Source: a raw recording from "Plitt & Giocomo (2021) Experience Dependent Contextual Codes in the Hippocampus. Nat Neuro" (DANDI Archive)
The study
Head-fixed mice run virtual linear tracks whose appearance is blended between two extremes (morph 0 and 1) during two-photon imaging of hippocampal CA1. 'Rare morph' mice train largely on the extremes; 'frequent morph' mice see all morphs equally often. It asks how prior experience shapes CA1 representations of position and context.

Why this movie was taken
One of many sessions collected to compare these groups; the excerpt was not chosen for its content. Awake female F5 (CaMKII-cre, frequent morph) runs for rewards. GCaMP6f (AAV1-CAG-FLEX) in excitatory neurons of the pyramidal layer brightens as calcium rises. Left: fluorescence. Right: same field, rise above each pixel's clip median divided by local noise; fine speckle is noise. 140 frames, 0-44.95 s, about 0.32 s each (5 raw frames averaged, rigidly aligned, smoothed over neighbouring frames), so fast events are blurred and steady brightness is absent at right. Scale not recorded; view may be rotated or mirrored. Laps: 53 (morph 0.75) to 1.1 s; 54 (0) 2.8-17.4 s; 55 (0.5) 19.1-34.9 s; 56 (0.5) from 36.5 s. Rewards: 9.2 s (259 cm), 29.1 s (322 cm). Near-stops around 8-12 and 28-30 s. Licking: 8.9-11.9, 23.7-32.4, 41.8-44.8 s. Animal and track are not shown.

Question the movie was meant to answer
Which cells become active, when, and how does this relate to position, running, reward and track morph across laps?

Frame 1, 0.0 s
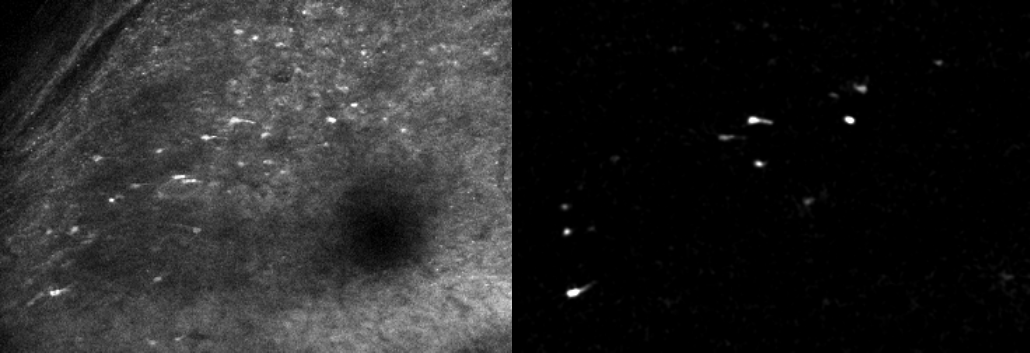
CA1 is ending lap 53 (morph 0.75) with only a small ensemble active: about half a dozen neurons are well above their own clip median, a few others weakly so, and the rest of the field is quiet. These are excitatory, presumably pyramidal, neurons. When one fires a burst, voltage-gated channels admit calcium, GCaMP6f binds it and brightens within tens to hundreds of milliseconds, then fades over several hundred more, so each signal reports recent spiking rather than single spikes.

Two of the strongest cells show calcium in the soma and in a tapering process beside it, probably a proximal dendrite lying in the imaging plane where the plane cuts the curved layer obliquely. Several somata bright in raw fluorescence are absent from the change map, so brightness alone does not mean activity.

In other work, CA1 place cells fire at restricted track positions, driven by CA3 and entorhinal input, and many change their firing when the context changes. The active cells, scattered rather than clustered, fit such a sparse code for the track's end, but one frame cannot separate position from running or chance. The coming laps, morph 0 and then two at 0.5, with rewards and pauses, will test which cells return where, and in which context.

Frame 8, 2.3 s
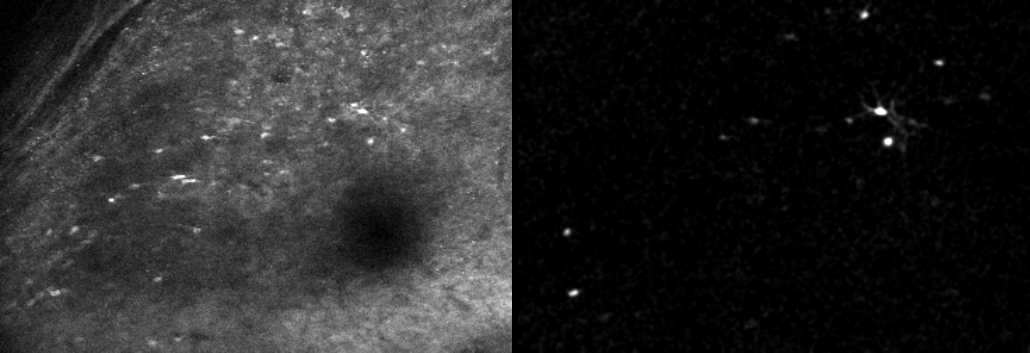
CA1's lap-end ensemble winds down and a different few cells take over in the gap between laps. Most cells active at 0 s dim progressively, some gone by 1.3 s, while two on the side of the field away from the newcomers stay lit at 2.3 s. A decay over 1-2 s is longer than expected after a few spikes, so those cells either kept spiking or had large transients that clear slowly.

An elongated soma lights briefly near 1.0 s, as lap 53 ends, and another cell peaks near 1.3 s and fades by about 1.9 s. Then two neighbours switch on: a compact soma first, and about 0.3 s later a cell whose calcium jumps between 1.9 and 2.3 s, revealing several branching dendrites, perhaps basal ones lying in the plane. Calcium throughout this arbor suggests a strong burst with back-propagating spikes, possibly a dendritic plateau; fluorescence alone cannot separate them. In other work, plateaus can create place fields, so its activity in later laps is worth following. The turnover could reflect lost track cues, changed running or spontaneous firing.

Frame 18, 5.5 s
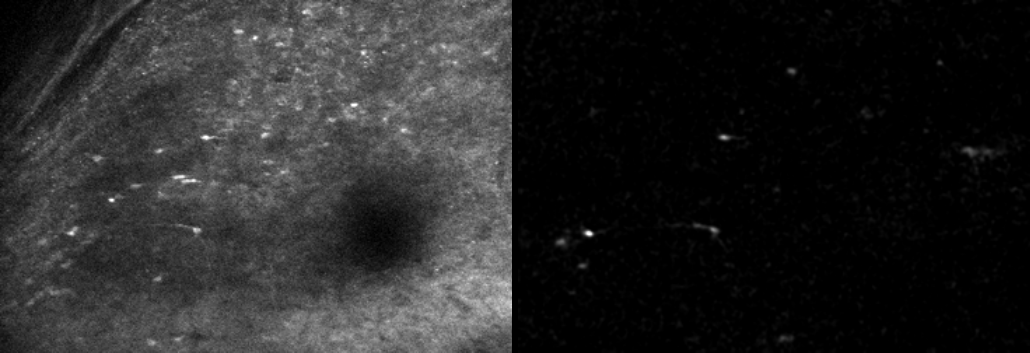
As lap 54 (morph 0) begins at about 2.8 s, CA1 hands activity on to successive small groups of cells. The branching cell's dendrites have lost most of their signal by 3.2 s, while its soma stays bright to 3.9 s and is nearly gone by 5.5 s. Thin dendrites probably clear calcium faster because of their high surface-to-volume ratio, though weaker dendritic signal also sinks into noise sooner. This burst started before the lap did, so morph 0 cues on the track cannot have triggered it.

A soma with a short process, quiet at 3.9 s, is strong at 4.5-4.9 s and dimming by 5.5 s. By then another compact soma is active, along with a cell whose calcium fills a long, thin process, probably an apical dendrite lying in the plane. A diffuse patch at the field's far edge may be out-of-focus dendrites.

Such brief, staggered turns fit place cells firing in sequence, but one pass cannot separate position from elapsed time or running.

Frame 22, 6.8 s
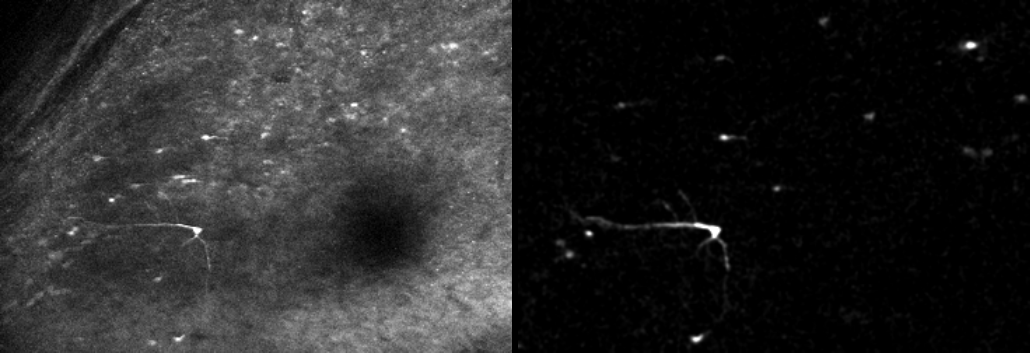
One pyramidal cell now dominates CA1's response. The neuron with the long process ramps up from 5.5 to 6.8 s, and its whole shape emerges: a thick process with side branches and a fork at its far end, and thinner dendrites on the soma's opposite side. That layout supports the apical reading, with probable basal dendrites opposite. Soma and trunk keep brightening for over a second, so repeated spikes or bursts are probably adding calcium faster than it clears. Back-propagating spikes cross dendrites in milliseconds, so the branches' gradual appearance reflects signal rising above noise, not slow spread. A plateau could contribute.

Other cells take staggered turns: one with short dendrites flares by 6.1 s, then its dendrites fade while its soma stays bright; another rises and dims by 6.8 s. The soma active at 4.5-4.9 s brightens again, so it was not limited to one brief turn.

All this precedes the 8 s slowdown, licking and reward, so reward delivery cannot have triggered it; position or anticipation remain possible.

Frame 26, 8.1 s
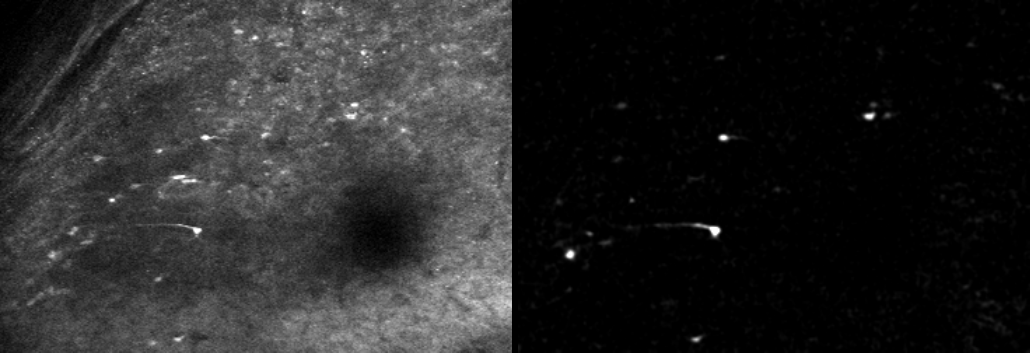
The dominant pyramidal cell has probably stopped bursting strongly, and its calcium is now clearing from thin dendrites first. The side branches and distal fork are weak by 7.4 s, the basal dendrites have almost gone by 7.8 s, and by 8.1 s the trunk is dim far from the soma while the soma stays bright. This order repeats the branching cell's earlier decay and fits faster extrusion from thin processes. Distal signal may also have started lower, since back-propagating spikes weaken with distance, and so sinks into noise sooner.

Meanwhile activity passes to other cells. A compact soma near the fork, faint at 6.8 s, is strong by 7.1-7.4 s, with thin processes briefly visible; a cell across the field rises almost in parallel, and both stay active at 8.1 s. The strong far-side cell of 6.8 s has faded.

This handover begins before the near-stop, licking and reward, so it could mark a new position, or slowing and anticipation as the mouse nears reward.

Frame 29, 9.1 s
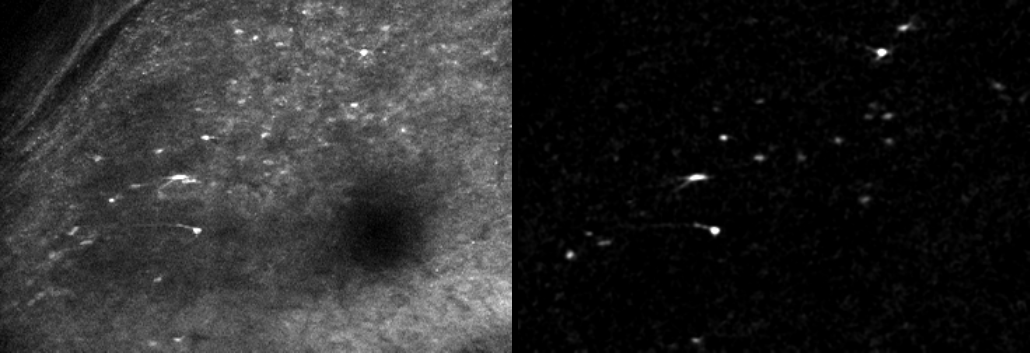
As the mouse nearly stops, CA1 recruits another group of cells before the 9.2 s reward. An elongated soma, last seen lighting weakly at the end of lap 53, and a distant cell light up by 8.4 s, and both are strong by 8.7 s, with short processes visible. They start before licking at 8.9 s, so neither licking nor reward delivery is likely to have triggered them; a position code, slowing or reward expectation could. In other work, some CA1 cells fire at set stages of approach to and departure from reward (PMC12229899).

By 9.1 s several scattered somata have risen weakly and almost together, with a stronger one beside the distant cell. Such co-activation could reflect a population burst, like those accompanying sharp-wave ripples during pauses, but without electrical recordings this is a guess, and a slight tissue shift on stopping could mimic weak signals.

The earlier ensemble winds down: the cell across the field drops sharply by 8.4 s, the one near the fork dims gradually, and the dominant pyramidal cell's soma stays bright above a fading trunk.

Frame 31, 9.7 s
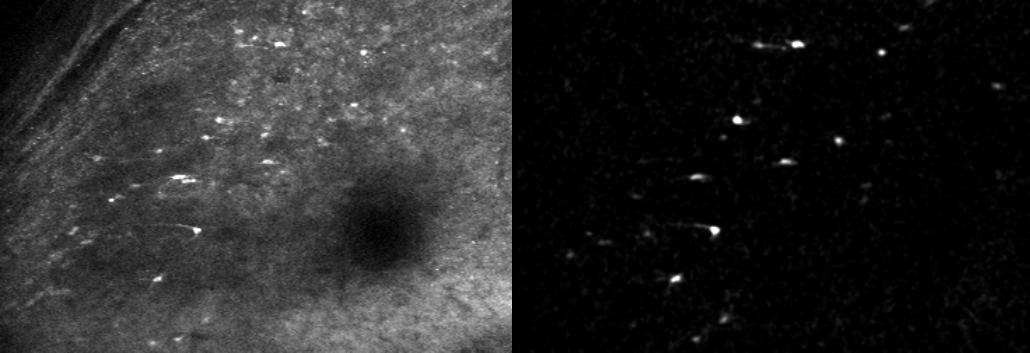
CA1 recruits another set of neurons just as the 9.2 s reward arrives. At least four scattered cells, quiet or barely visible at 9.1 s, appear weakly by 9.4 s and are strong by 9.7 s: a compact soma, an elongated one, one with short processes near the dominant cell, and one whose calcium also fills a long process, probably a dendrite. With the mouse almost stationary, their shared onset is hard to explain as stepping through place fields. Reward, licking or stopping could drive them, and so could a sharp-wave ripple, which other work finds more often after reward. Smoothing blurs the onset by about a frame, so it cannot be placed firmly after delivery.

Most of the weak group from 9.1 s fades, as after a brief burst of firing, but one member keeps rising. The distant cell loses its dendritic signal and dims; its neighbour and the elongated pre-reward soma also decline. The dominant cell's soma stays bright, so clearance is slow or spiking continues.

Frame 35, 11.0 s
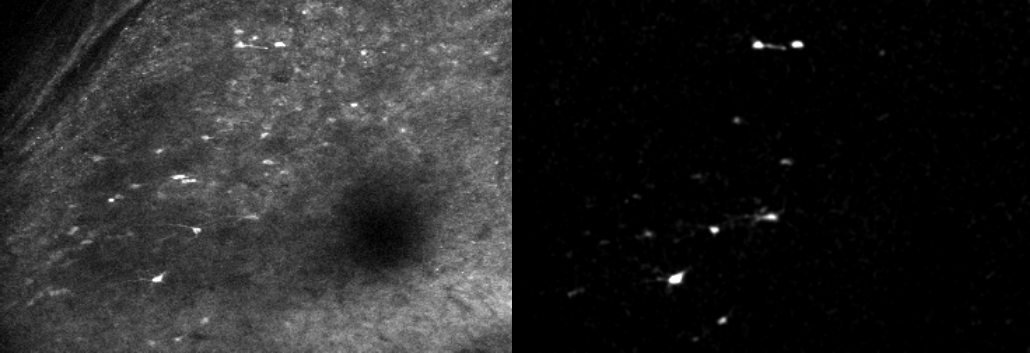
CA1's reward-time ensemble splits while the mouse is nearly still and licking. Several scattered somata dim steadily from 10.0 s and are faint or gone by 11.0 s, as expected if they burst once around reward and then cleared calcium. Others stay strong: two neighbouring somata, one of which brightens along with its connecting process by 10.0 s, and a cell with short dendrites. These probably kept spiking, which a single sharp-wave ripple would not easily explain, although clipped brightness hides their exact time course.

A further neuron, invisible at 10.0 s, joins at 10.3 s, about 1 s after reward. Its branching dendrites appear together with a weak soma, which strengthens by 10.7 s and outlasts the dimming branches at 11.0 s. A strong burst, or possibly a plateau, could fill the arbor. With little movement, position alone poorly explains this recruitment; reward consumption, licking or internally generated activity are better candidates.

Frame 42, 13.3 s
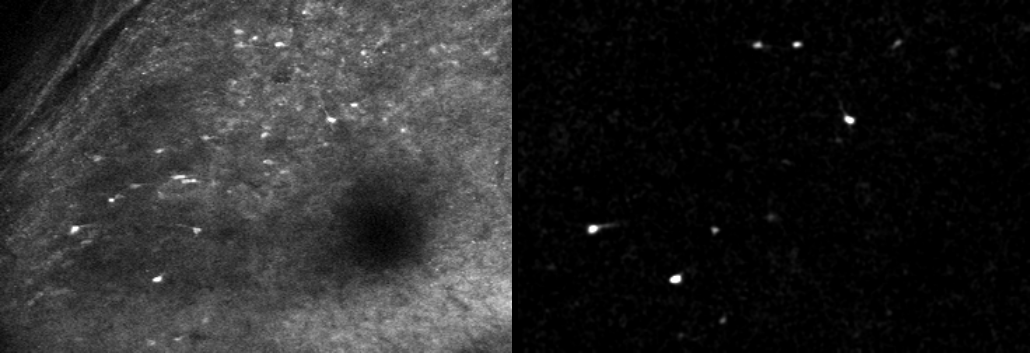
CA1 moves from its reward-pause ensemble to a smaller group as licking ends (11.9 s) and running resumes, around 12 s. Two separate somata that had fired around reward and faded by 11.0 s brighten again together, peak near 11.6-12.0 s and are faint by 12.6-12.9 s. They fire again while the mouse is almost still and licking, so changing position is an unlikely cause. The joint return of the same cells about 2 s later is what a ripple-related reactivation could produce, though continued reward consumption could too.

A neuron on the near side, just visible at 11.6 s, is strong by 12.3 s, filling a thick process and finer dendrites opposite, which are lost by 12.9 s while soma and thick process persist. Its first signal slightly precedes the end of licking, but smoothing leaves that order uncertain. Another soma starts weakly at 12.6 s and is strong, with a process, by 13.3 s. It follows the pause, so movement or a post-reward place field fits better, yet it is also one of the cells that marked lap 53's end, so it is not tied to this reward.

The branching cell and neighbouring pair dim. The short-dendrite cell loses its dendritic signal but keeps a bright soma, so it probably continues firing or clears slowly.

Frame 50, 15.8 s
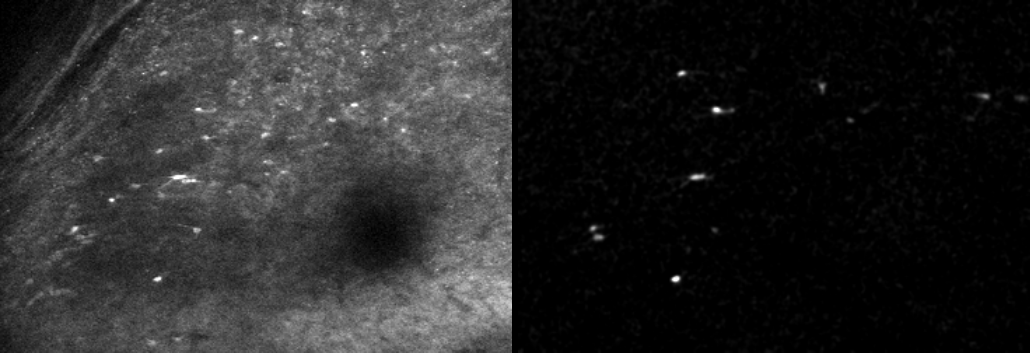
CA1 goes through a quiet spell, then recruits another group of neurons late in lap 54. The post-pause cells wind down: one distant soma flares briefly at 13.6 s and is nearly gone by 14.6 s, and the two somata with processes lose their process signal while their cell bodies dim more slowly. By 14.9 s only a few somata remain clearly active. One compact soma stays bright throughout, so it probably keeps spiking or started from a large calcium load.

At 15.5 s several scattered cells appear weakly, and by 15.8 s at least five are clearer, two with short processes. One lies beside a fading soma, so close neighbours take different turns. Another is the elongated neuron that fired before the 9.2 s reward and at lap 53's end. Here it fires while the mouse runs past about 365-385 cm, with no near-stop, reward or licking, so reward approach cannot be its only drive. The same conditions weaken a reward or ripple explanation for the group and favour overlapping place fields near the track's end, though speed or chance could also align them. A slight focus shift could add to the shared onset but would not readily explain such selective brightening.

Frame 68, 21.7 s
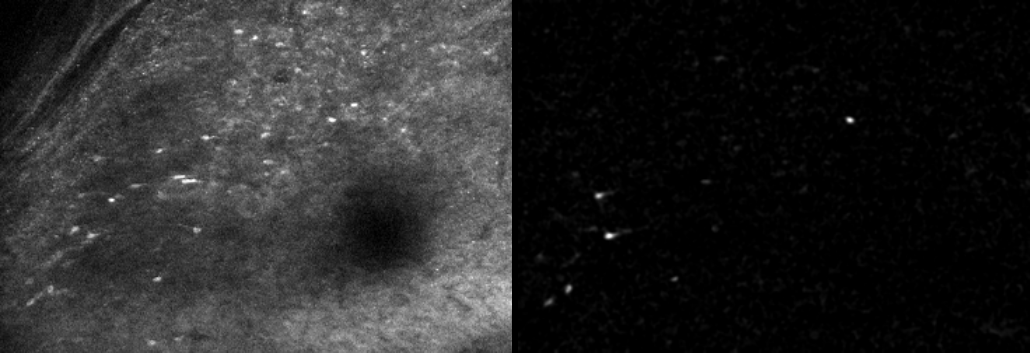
CA1 passes activity from the late-lap-54 group, through a few gap cells, to a new sequence in lap 55 (morph 0.5). Most late-lap cells peak by 15.8-16.8 s and are faint by 17.8 s, just after the lap ends, as expected if their firing stopped before it did. A far-side soma is then strong at 17.8-18.8 s, joined by two others by 18.8 s, and it is gone by 19.7 s. Two far-edge cells persist from 15.8 to 19.7 s, so prolonged firing or slow clearance blurs any tie to one place.

After lap 55 begins at 19.1 s, one mid-field soma is strong at 19.7-20.7 s but lost by 21.7 s. A second, faint at 19.7 s, peaks near 20.7-21.0 s and persists. It is the soma that marked lap 53's end and fired after the pause in lap 54, at about 270-350 cm; now it fires near 50-150 cm, so it has several fields, shifts with the track's morph or fires irregularly. By 21.7 s two near-side neurons with processes and two smaller somata have strengthened. None of these early cells fired at matching positions in lap 54 (morph 0), which would fit a context-dependent map. With no reward or licking, the staggered turns fit place fields, though running or elapsed time remain possible. The long-lasting compact soma finally dims, more like slow clearance after prolonged firing.

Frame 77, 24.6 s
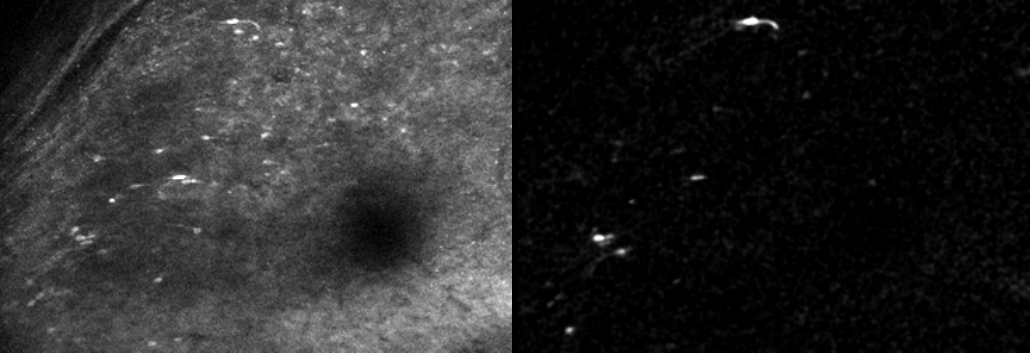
CA1 hands lap 55 (morph 0.5) from one ensemble to another, and one far-side pyramidal cell apparently bursts twice. The two near-side neurons stay strong until 22.0-22.3 s and lose most of their process signal by 22.6 s; one is nearly gone by 23.3 s, while the other's soma halves but stays visible. The mid-field soma fades with them.

The far-side cell, silent at 22.6 s, fills its soma, a thick curved dendrite and a faint thin process opposite by 23.3 s. These processes dim by 23.9 s, then brighten again by 24.6 s. Clearance alone cannot reverse this, so a second burst probably reloaded the dendrites with calcium.

The elongated neuron and a tight cluster beside the fading near-side soma also appear by 23.3 s, before licking starts at 23.7 s, so licking is unlikely to have triggered them. By 24.6 s one cluster member has flared, and a neighbour with branching dendrites has joined, as has another near-side soma. This second wave could reflect position, licking or reward expectation, but not delivery, which comes at 29.1 s.

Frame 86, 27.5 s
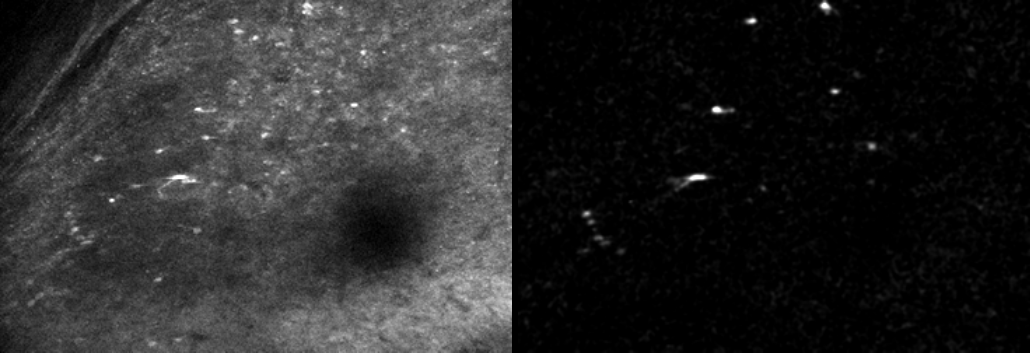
CA1 moves through another staggered set of neurons as the licking mouse nears its second reward. The far-side double-burst cell loses its dendritic signal by 27.2 s while its soma persists, so no third strong burst is evident. In the cluster, the branching neuron loses its dendrites by 25.2 s as its soma peaks, then dims along with its neighbour. A chain of weaker somata beside them lingers.

Two scattered somata take brief turns around 25.2-26.5 s, then another peaks near 26.8 s and a far-edge cell by 27.2 s. The elongated soma, weak and steady until 25.9 s, strengthens and fills branching processes by 27.5 s, so it probably began firing harder; a cell with a short process ramps up in parallel.

Licking continues throughout, so its onset cannot explain these separate turns, and the 29.1 s delivery is still ahead. The elongated soma also fired before lap 54's reward, about 50 cm earlier on the track, which would suit reward approach or slowing. But it and the short-process cell also rose together at 15.5-16.8 s, during unrewarded running late in lap 54. The pair therefore probably shares an input, or has several fields, and reward approach can be only part of its drive.

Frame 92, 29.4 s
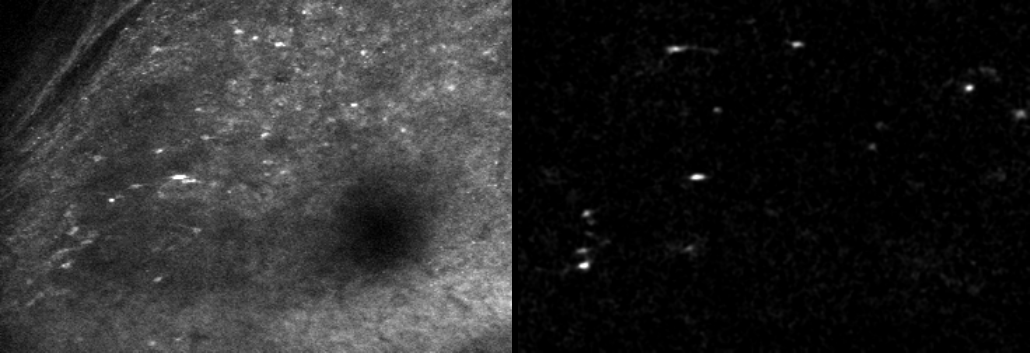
CA1 shifts from an approach ensemble to another group around the 29.1 s reward, and one of these cells repeats what it did at 9.2 s. The elongated neuron's branches are clearest at 27.8 s and almost gone by 29.1 s while its soma stays bright, so its strongest firing probably ended before delivery. The short-process cell declines in parallel and is nearly gone by 29.4 s. This favours approach, position or slowing over reward receipt.

As the mouse slows, one clustered soma strengthens and another flares from faint at 27.5 s to strong by 28.1 s; both dim by 29.4 s. A far-side soma climbs from about 28.5 s, beginning before delivery.

Around delivery, three cells join: a soma just below the flaring one and a neuron with a long, thin process, both faint at 29.1 s and clear by 29.4 s, plus a soma that is silent at 29.1 s. This last cell is one of the neighbouring pair recruited at the first reward, at 259 cm; now it turns on at about 321 cm, again in the first frame after delivery. Reward consumption or stopping therefore fits it better than one fixed position, and licking onset does not fit, because licking began over 5 s earlier. The other first-reward cells stay silent, so reward did not recruit one fixed group. Smoothing still blurs whether onsets truly follow delivery.

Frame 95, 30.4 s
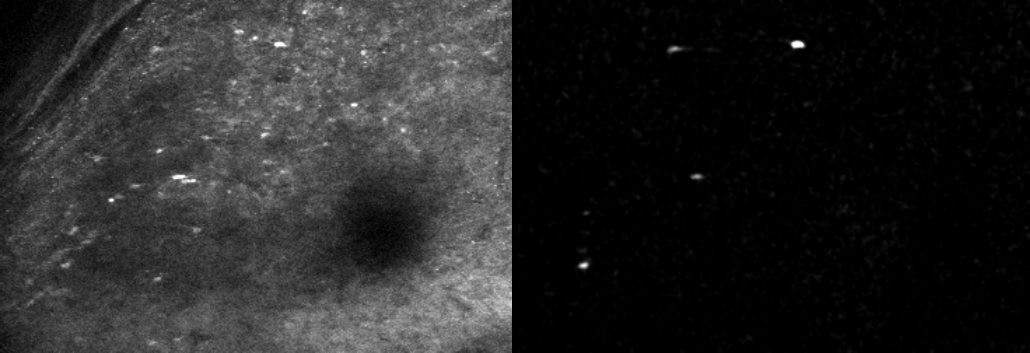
CA1's activity narrows to a few cells after the 29.1 s reward, and no clear new neuron joins as the near-stop ends around 30 s. The three cells recruited near delivery share a peak or plateau around 29.8 s and then diverge. The long-process neuron dims by 30.1 s, its thin process breaking up first, so its burst was probably brief. The soma below the cluster's flaring cell fades more slowly. The third, the soma that had also answered the first reward, strengthens sharply by 29.8 s, with a short process, and stays bright at 30.4 s. It held its calcium for seconds after the first reward too, which suggests continued spiking or a large calcium load, though clipped brightness hides which.

A shared onset with unequal durations could follow one ripple or reward-related input, with some cells firing longer. The elongated approach neuron and the far-side soma keep fading, the latter almost gone by 30.4 s. Licking continues throughout, so licking alone does not sustain these cells. Unlike the first reward, no branching neuron appears about 1 s after delivery, so that recruitment was not a fixed response to reward.

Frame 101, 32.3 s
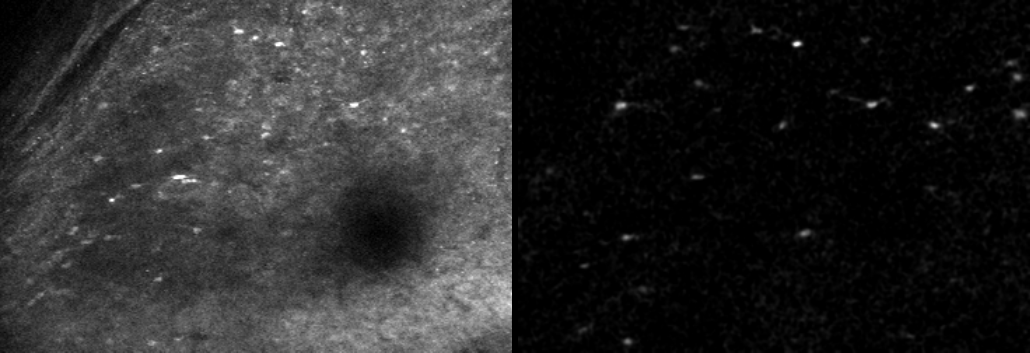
CA1 goes from near-quiet to its broadest recruitment since the second reward, now with the mouse running again. Until 31.0 s only reward-time and approach cells remain, all fading except the brightest reward-time soma, which dims slowly and is still visible at 32.3 s.

Two far-apart somata then start by 31.4 s. One peaks near 31.7 s and has faded by 32.3 s. The other, which persists, is the far-side soma that had climbed before the reward and died away by 30.4 s; a far-edge cell that accompanied it then returns with it now, so this pair probably shares an input. At 31.7 s a neuron fills several branching dendrites, which are gone by 32.3 s while its soma remains, repeating the burst-then-clearance pattern. Over 32.0-32.3 s at least five more scattered cells strengthen, two with long processes.

These onsets come 2-3 s after delivery and spread over about 1 s, so a single ripple or the reward itself explains them poorly. Overlapping place fields or resumed running fit better, as after lap 54's pause. Background speckle also rises, so slight tissue movement may add to the weakest signals, but not readily to whole arbors.

